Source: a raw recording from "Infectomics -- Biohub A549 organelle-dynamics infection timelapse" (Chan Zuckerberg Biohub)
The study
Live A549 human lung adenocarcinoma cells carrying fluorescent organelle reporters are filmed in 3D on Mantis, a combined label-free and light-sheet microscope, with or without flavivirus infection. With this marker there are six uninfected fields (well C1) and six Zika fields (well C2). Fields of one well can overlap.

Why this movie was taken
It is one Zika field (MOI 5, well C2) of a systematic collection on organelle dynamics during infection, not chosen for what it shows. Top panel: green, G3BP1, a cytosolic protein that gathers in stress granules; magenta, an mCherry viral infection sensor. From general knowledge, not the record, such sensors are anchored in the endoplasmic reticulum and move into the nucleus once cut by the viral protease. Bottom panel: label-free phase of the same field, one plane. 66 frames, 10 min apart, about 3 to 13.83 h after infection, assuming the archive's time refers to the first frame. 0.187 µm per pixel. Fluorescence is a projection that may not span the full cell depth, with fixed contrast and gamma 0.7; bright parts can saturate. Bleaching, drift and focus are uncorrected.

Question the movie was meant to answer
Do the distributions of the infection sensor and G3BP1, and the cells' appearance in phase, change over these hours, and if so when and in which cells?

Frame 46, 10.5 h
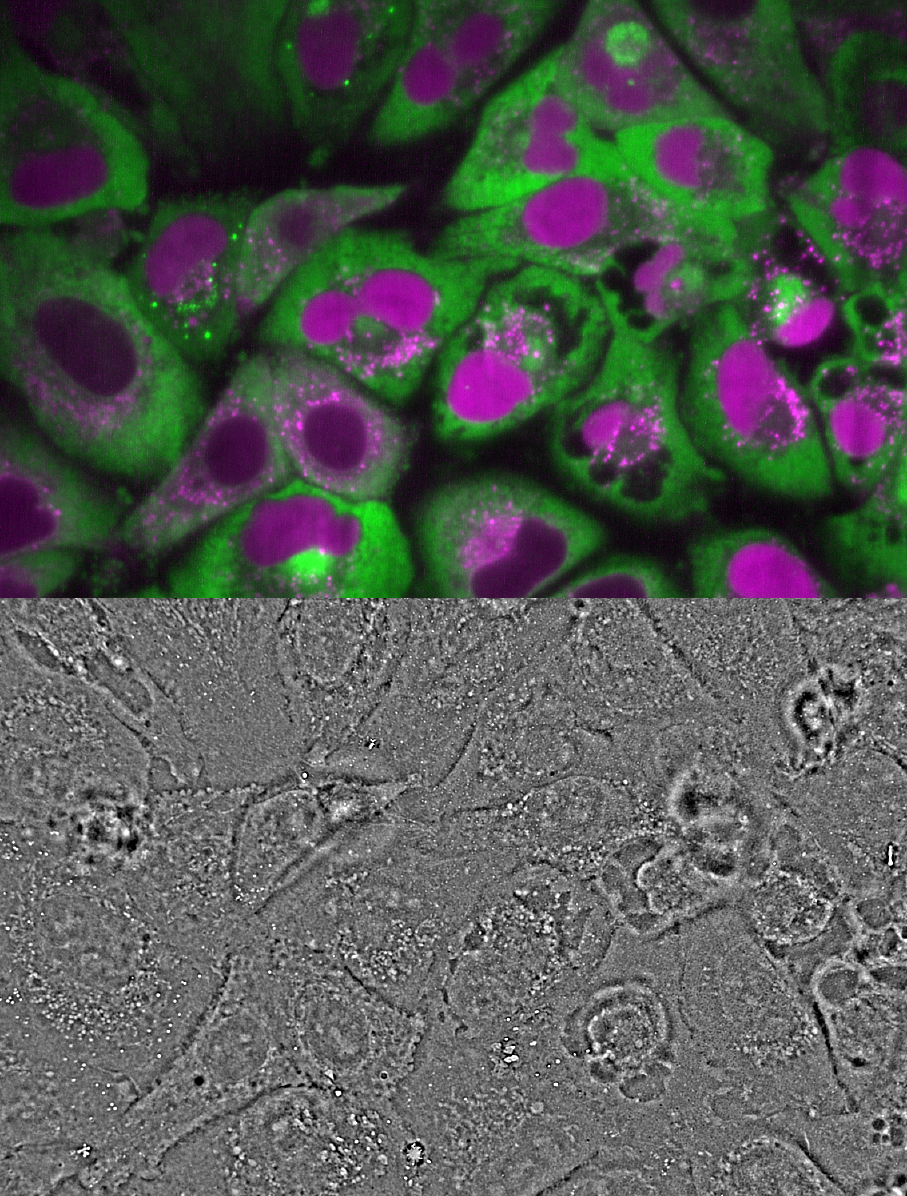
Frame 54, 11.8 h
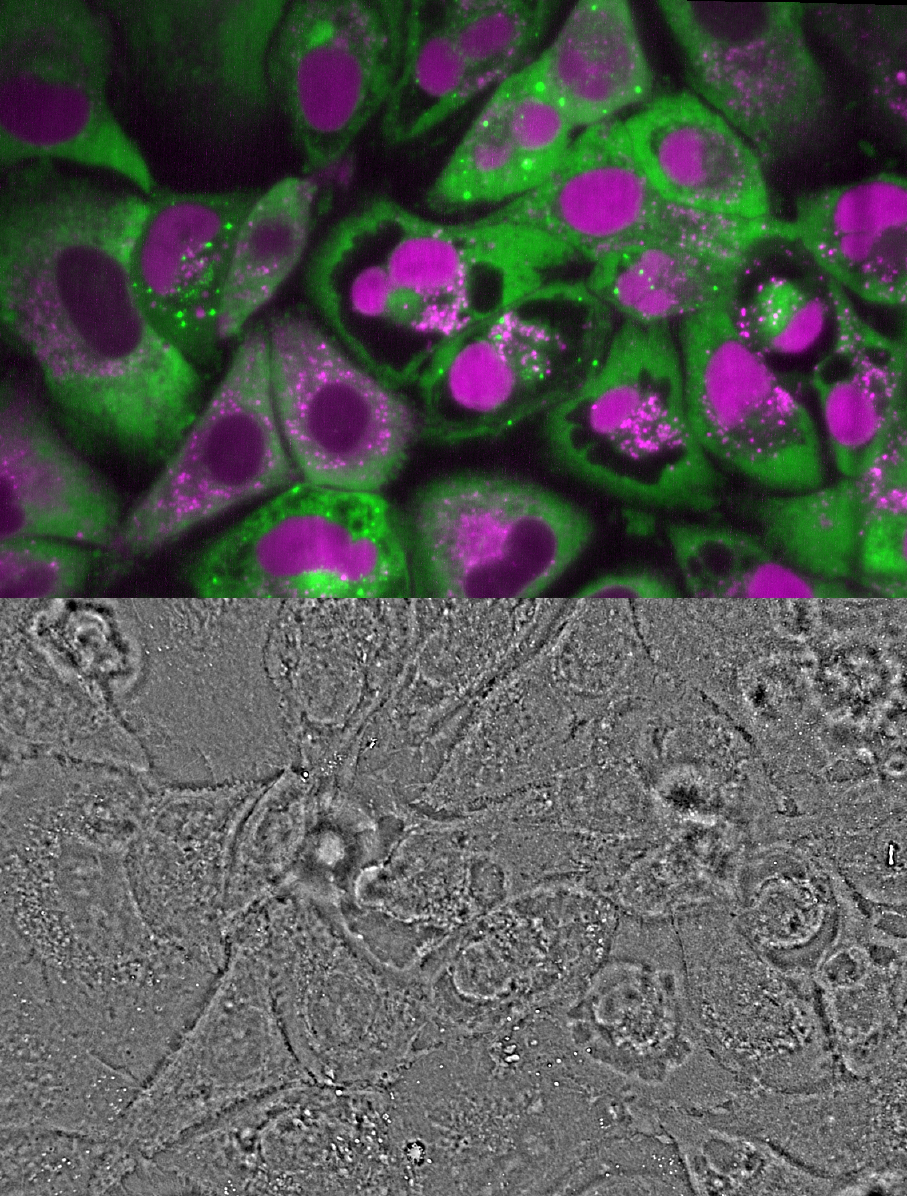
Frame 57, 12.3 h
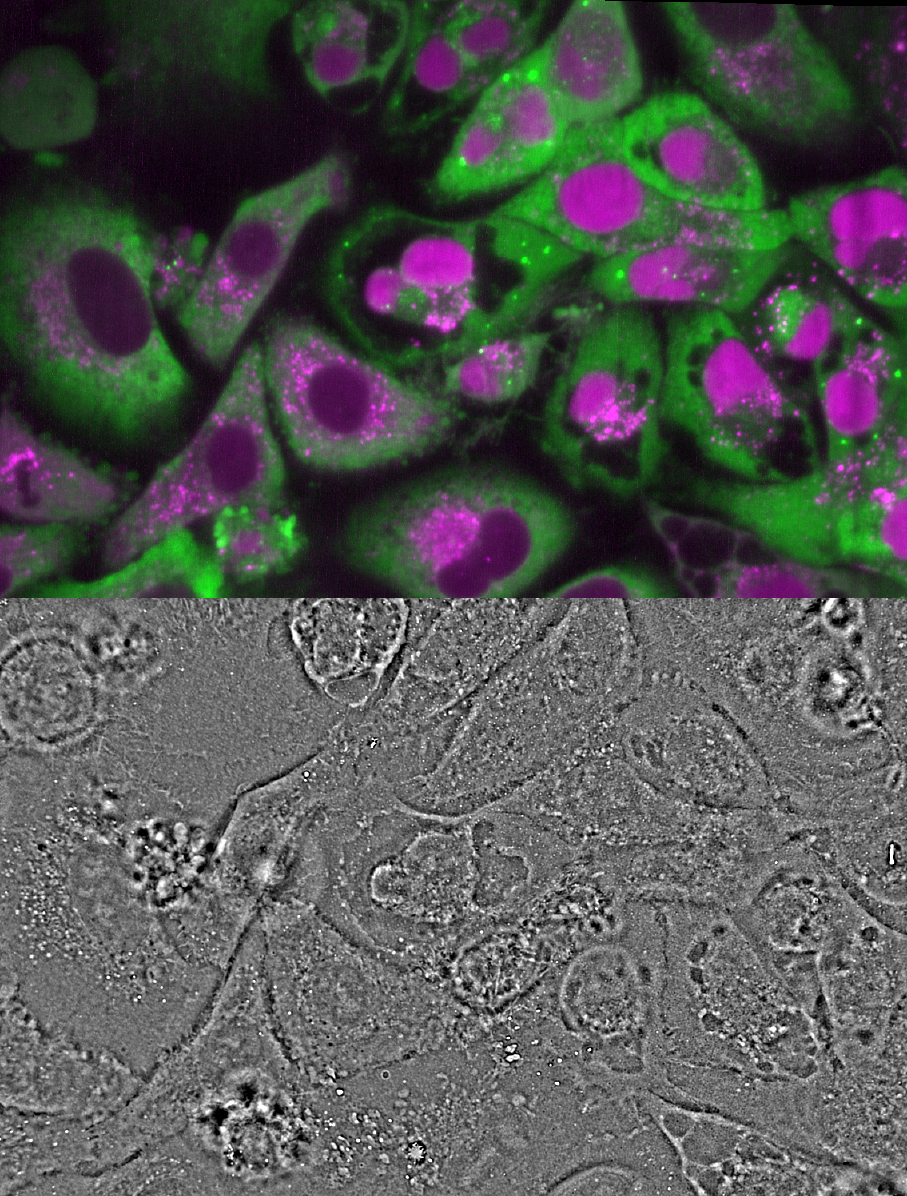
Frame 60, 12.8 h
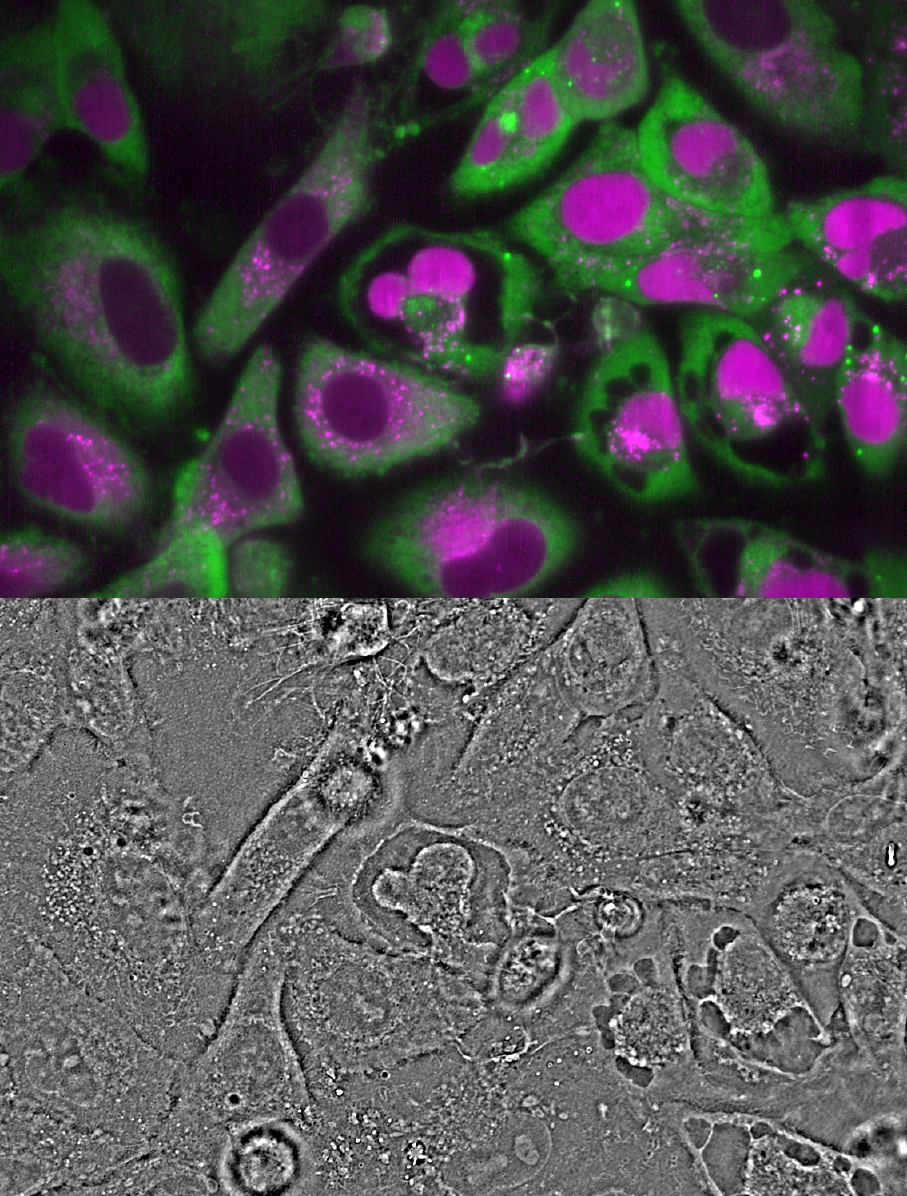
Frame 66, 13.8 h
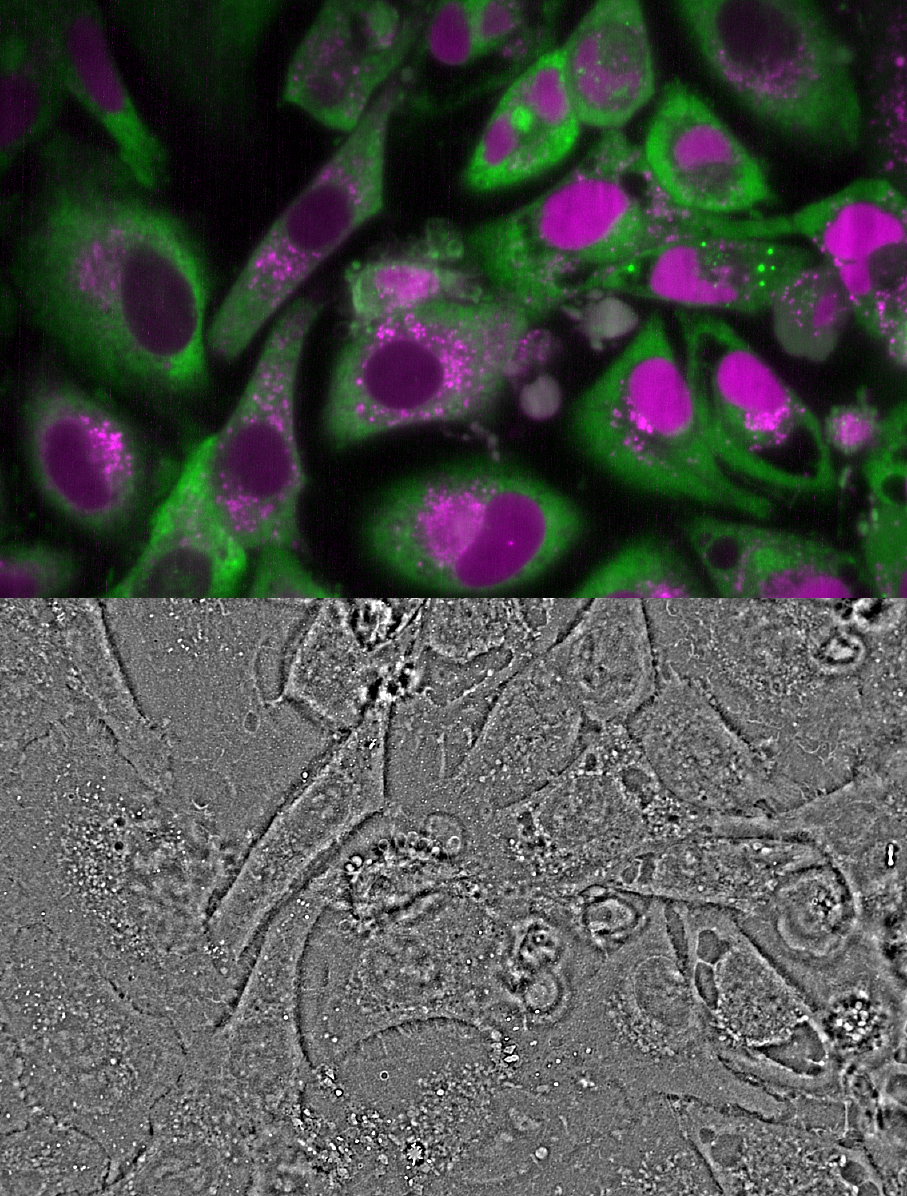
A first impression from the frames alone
Extensive vacuoles disappear and the flat cell spreads again with diffuse G3BP1 despite bright nuclear sensor. Seen: G3BP1-free spaces open by 10.2-10.3 h and surround the core with sharp rounded edges until about 13.2 h. They are gone by 13.3-13.5 h, and the cell has a broad smooth cytoplasm to 13.8 h without breaking up. Inference: swelling at this stage need not be a commitment to death, so compartments may drain, be resorbed or discharge. Survival is followed for only about half an hour, so recovery is not shown. A closing vacuole in another cell preceded lysis.

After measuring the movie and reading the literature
Some Zika-infected cells lose big vacuoles and live
In five Zika-infected lung cells picked by eye, large clear spaces around the nucleus closed; two of the cells then died within about two hours and three were still attached when filming stopped, so closing is neither instant death nor shown recovery.

What cannot be answered comes first: the cell in question is followed for only 30 min after its vacuoles close, no membrane or viability marker is present, and no raw stacks are available. Recovery and mechanism are therefore untested.

The observation itself holds. The cell descends from a binucleate cell that divided near 5 h, and its sensor is nuclear before any vacuole appears. Spaces without G3BP1 open at frames 43-46 around a rounded core, shrink at 56-58 and grow again at 59-62. They then vanish quickly: dark area in a ring round the core is 76 µm² at frame 61, 61 at 62, 25 at 63, 12 at 64. Three earlier automatic measures failed, and one rose after closure because it counted the thin cell margin. Phase is the independent check: sharp septate vacuoles at frames 60-61, none clear from 63. The hand-drawn outline grows from about 470 to 685 µm². A sister cell about 19 µm away keeps its vacuoles in both channels, so a general focus or projection change is unlikely.

I found five closures by eye. In two of five, death followed: a cell at the right edge is a pale round body at frame 66, and one in field_C_2_000002 closes by frame 50 and blebs apart at 58-60. Three of five were attached at the end. The clearest is a second cell of the main movie: vacuoles at 43, gone by 48, attached 3 h later with a smaller nucleus and G3BP1 granules. The third survivor stays thin and dim, and is weaker evidence. All come from one well, and the number of all vacuolated cells was not counted. Two other Zika movies gave no clear closure, one of them seen only in overview. One uninfected movie showed no such vacuoles in sampled frames.

In these cells, then, closure was not always followed by prompt death, but it is not rescue: the sensor stays nuclear. Whether fluid returns to the cytosol or leaves is undecided, since one cell's G3BP1 dims on closure and the other's brightens. An ER origin is only inferred.

The nearest opened paper, PMC11581322, shows transient vacuoles in BK polyomavirus infection, with endo-/lysosomal origin and slower reversal. For Zika, PMC9555206 treats vacuoles as a sign of death; Monel 2017 could not be opened. My searches found no closure with survival for Zika. What is left as new is the timing and mixed fate in single A549 cells. An ER-lumen marker, a fluid tracer and longer filming would settle it.

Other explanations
1. Vacuoles moved out of the imaged depth, or projection artefact: about 0.07 for A. The projection may not span the cell, so a shift of the core could in principle hide vacuoles. Against: the sister cell keeps hers in the same frames, single-plane phase agrees, and the phase rim round the core flattens. Not excluded without raw stacks.
2. Pre-lytic closure: fits C and the upper cell of field_C_2_000002; not B within 3 h; open for A (about 0.25), followed for only 30 min.
3. Discharge outside versus return of fluid to the cytosol: undecided, and the two cells disagree. A: outline grows and G3BP1 dims (dilution or flattening). B: outline shrinks (324 to 263 µm², f46-48) and cytosol brightens (0.29 to 0.43), as for volume loss.
4. Clefts or folds round a retracted core, not membrane-bound vacuoles: about 0.15. Ring shape and rounded core fit this; rounded, septate spaces in phase (f60-61) speak against it. No membrane marker.
5. Identity swap: about 0.02; frames 51-66 viewed consecutively.

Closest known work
Nearest opened: PMC11581322 (passages). BK polyomavirus vacuoles are transient: early wave mainly reversed by 36 h, late wave also seems transient, some cells die before reversal. Differs in virus, cell, longer times and endo-/lysosomal origin.
Nearest for the virus, opened: PMC9555206 (passages). Zika vacuoles in neural progenitors, treated as a sign of death; electron microscopy, no single-cell fate. It cites Monel 2017 for vacuolation and paraptosis-like death in HeLa cells, fibroblasts and astrocytes.
PMC5470047 (Monel 2017): tried, not in the open collection; whether it reports closure with survival could not be checked.
PMC9640912 (passages): dengue imaging with an ER-anchored protease sensor entering the nucleus from about 8 h; nothing on vacuoles in the passages found.
PMC4329815 (passages): macropinocytic vacuoles and methuosis; no reversal passage found.
Left as new: only the single-cell timing and mixed fate of closure in Zika-infected A549 cells.

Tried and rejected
Three automatic vacuole measures failed on visible cases; values are given above. Nuclear shrinkage with vacuole opening was tempting (A about 145-200 to 60-100 µm², about 127-131 at f63-66; B as above), but segmentation jumps when organelles overlie the nucleus and B's nucleus does not recover, so no exchange of volume between nucleus and vacuoles is claimed. An integrated-G3BP1 balance (A 2488 to 2860, B 1574 to 1740 units) was rejected because outlines are by hand and the projection is incomplete. Phase is blank at frame 14 only; no repeated frames by the difference test.

